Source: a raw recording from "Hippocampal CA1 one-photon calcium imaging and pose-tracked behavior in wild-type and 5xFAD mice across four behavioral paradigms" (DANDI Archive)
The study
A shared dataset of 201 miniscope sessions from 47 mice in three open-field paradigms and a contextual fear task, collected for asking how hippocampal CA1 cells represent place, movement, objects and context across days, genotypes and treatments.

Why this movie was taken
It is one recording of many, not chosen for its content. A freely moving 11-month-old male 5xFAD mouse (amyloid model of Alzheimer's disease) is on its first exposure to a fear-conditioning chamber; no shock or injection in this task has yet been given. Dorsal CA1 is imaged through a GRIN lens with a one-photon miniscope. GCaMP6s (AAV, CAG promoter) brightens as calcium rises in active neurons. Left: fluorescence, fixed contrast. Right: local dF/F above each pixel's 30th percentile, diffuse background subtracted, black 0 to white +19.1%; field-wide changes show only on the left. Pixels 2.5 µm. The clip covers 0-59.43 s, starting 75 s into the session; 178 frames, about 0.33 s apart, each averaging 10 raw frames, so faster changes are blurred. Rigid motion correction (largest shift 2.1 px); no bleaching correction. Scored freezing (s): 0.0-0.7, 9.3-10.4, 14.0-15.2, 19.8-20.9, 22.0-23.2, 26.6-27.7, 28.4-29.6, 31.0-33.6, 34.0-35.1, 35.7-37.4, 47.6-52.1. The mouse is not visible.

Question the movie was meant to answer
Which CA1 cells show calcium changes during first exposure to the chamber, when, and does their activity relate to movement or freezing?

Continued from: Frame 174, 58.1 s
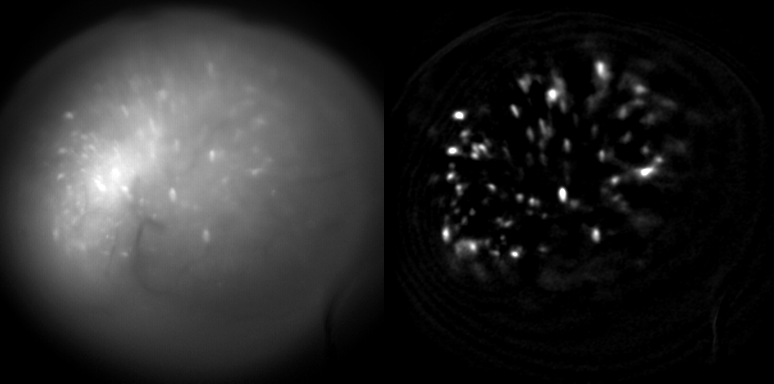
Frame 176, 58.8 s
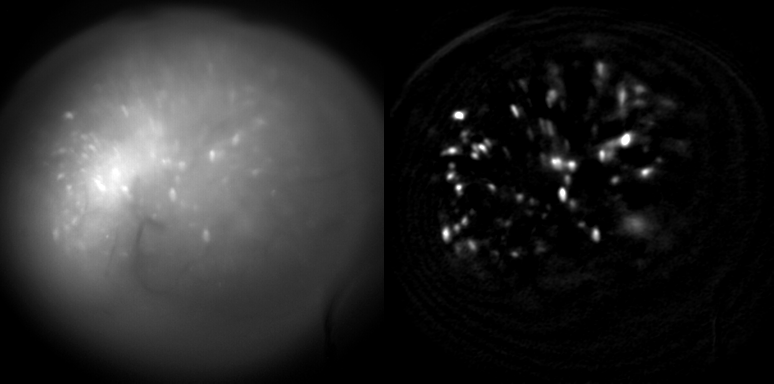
CA1 swings its joint burst back from the outer cells toward the middle of the field, with the mouse still outside scored freezing. Two neighbouring cells just above the persistently bright one right of the vessel are dark at 58.1 s, blurred at 58.4 s and distinct and strong by 58.8 s. Over the same steps a right-hand cell climbs from faint to beyond the display limit, while its inner neighbour brightens; the bridge between them could be a dendrite or overlapping blur. Raw fluorescence confirms these rises, so fresh bursts under shared excitatory input are likely.

The outer right-hand cell shrinks gradually, as calcium clearance would allow. The upper-group cell loses much of its signal by 58.4 s, quick for GCaMP6s, so focus shift may contribute, and the edge arc's return by 58.8 s makes a new upper-right streak doubtful. A diffuse glow at the lower right builds steadily, perhaps an out-of-focus cell. The persistent cell and its lower-right neighbour change little, arguing against a uniform shift.

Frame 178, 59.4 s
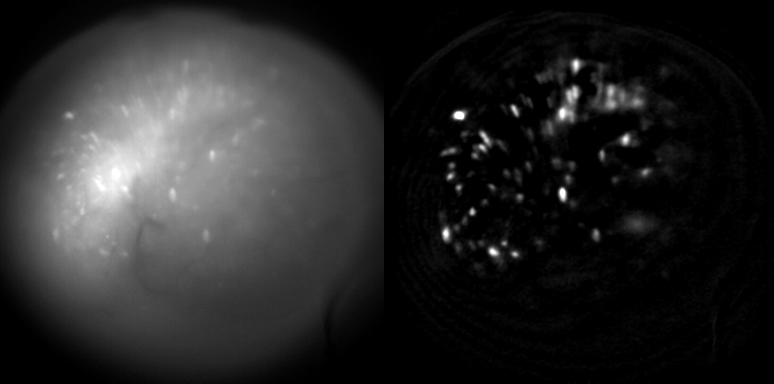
CA1 ends the clip still exchanging active cells, with the mouse outside scored freezing: activity leaves the middle of the field for the upper group and the bright patch's lower margin. A top cell becomes intense at 59.1 s, and by 59.4 s cells below it have joined. On the lower margin, one cell strengthens through both steps as a neighbour brightens. Raw fluorescence supports the main rises, probably fresh bursts. The diffuse upper patch is less certain, since raw streaks sharpen there and focus shift may contribute.

The right-hand cells dim gradually, as calcium clearance would allow. The two central cells above the persistent one lose about two thirds of their rise within 0.7 s. That is at the fast end of the fades in this clip but not outside them, so a brief burst that stopped abruptly can explain it; the edge arc weakens at the same time, so a small movement contribution remains possible. The persistent cell and the far-left cell hold steady.

Across the clip, activity is broadest outside freezing and tends to rise and fall with the body motion index. That index is not speed or position, so neither place coding nor speed tuning is established.

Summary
Dorsal CA1 pyramidal neurons combine CA3 and entorhinal input under local inhibition, so in a new chamber only a changing subset normally fires. GCaMP6s reports the resulting calcium and outlasts the spikes. Here, scattered cells were already raised at 0.0 s, while the mouse was scored immobile. Activity then turned over within seconds, with joint bursts around 6, 13, 22, 26 and 31 s separated by lulls. One cell at the bright patch's lower edge burst strongly at 0.3, 12.4, 24.8 and 42.6 s. A recognisable core group rose together at 30.9, 35.9, 38.6 and again 45.7 s, which suggests shared drive returning to the same cells.

From about 38.9 to 46 s, outside scored freezing, recruitment broadened and passed between groups as earlier cells faded. It was subsiding before the longest freezing bout (47.6-52.1 s), when fewer cells stayed bright. After that bout a second broad episode grew as the mouse resumed moving, was widest at 57.4 s and was still changing at 59.4 s. Successive excitatory inputs probably selected these groups. Residual sideways tissue shift was small, so it cannot explain the broad episodes, but focus shifts may have added some faint or diffuse signals.

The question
The movie answers this partly. It shows clearly that individual CA1 cells change and when: the core's elongated cell at 38.6 s, upper and right-hand cells at 44.0 s, the right-hand pair at 55.4 s, and the upper group and patch margin at 59.4 s, the strongest supported by raw fluorescence. It also shows a relation to movement, as correlation only. The size of the active area follows the video-scored body motion index in 2 s steps (r = 0.64; none of 29 circular shifts reached it), both broad episodes began as the index rose, and in the nine scored pauses beginning between 9.3 and 35.7 s activity fell to about 40% of that expected by chance within 0.3-1.3 s of their start (circular-shift p about 0.01, exploratory). The link is loose: the lull at 5.0 s needed no freezing, one cell fired abruptly within a pause at 32.9 s, and activity in the longest bout, with almost no movement, still exceeded 90% of the frames before 38 s. One-minute clips from three other mice gave r = 0.15 (5xFAD), 0.43 and 0.29 (both wild type), so the relation is neither uniform nor shown to depend on genotype. In freely moving APP/PS1 mice, CA1 calcium activity is excessive in exploration and reduced in quiet wakefulness (PMC9723144), but one 5xFAD clip cannot test that. Position and speed were not measured, so place coding is untested. With no shock given, freezing here cannot be read as learned fear.

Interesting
1. The core group reactivated together at 30.9, 35.9, 38.6 and 45.7 s. Its members lie about 180-300 µm apart, and over the whole clip their raw traces correlate at 0.70, more than almost any random trio of cells. It could be an assembly sharing input; voltage imaging in other mice finds synchronous CA1 ensembles during novel exploration, in both locomotion and immobility (PMC12517686). Confidence is high for recurrence and low to moderate for an assembly. Test coactivity after source extraction and motion rejection, then across days.

2. One cell at the bright patch's upper-left margin appeared at 48.4-48.7 s, stayed intense through the rest of the longest freezing bout and began to fade 1-2 s after it ended. It could prefer immobility, or the place where the mouse stopped; in head-fixed mice CA1 place cells still encode location during immobility (PMC13400744). Confidence is low, because this is one bout and it was not strongly active in the earlier short pauses. The cell bright near there at 59.4 s is a separate neighbour. Test its response over every pause in the session, controlling for position.

3. Processes spread up to about 150 µm around one cell at 44.3-45.0 s and faded by 46.3 s while its soma stayed bright. This suggests dendritic calcium, perhaps in an interneuron, since CAG is not neuron-specific. Confidence is low, because vessels or neuropil exposed by a focus shift could look similar. Test with interneuron-specific GCaMP and two-photon imaging.

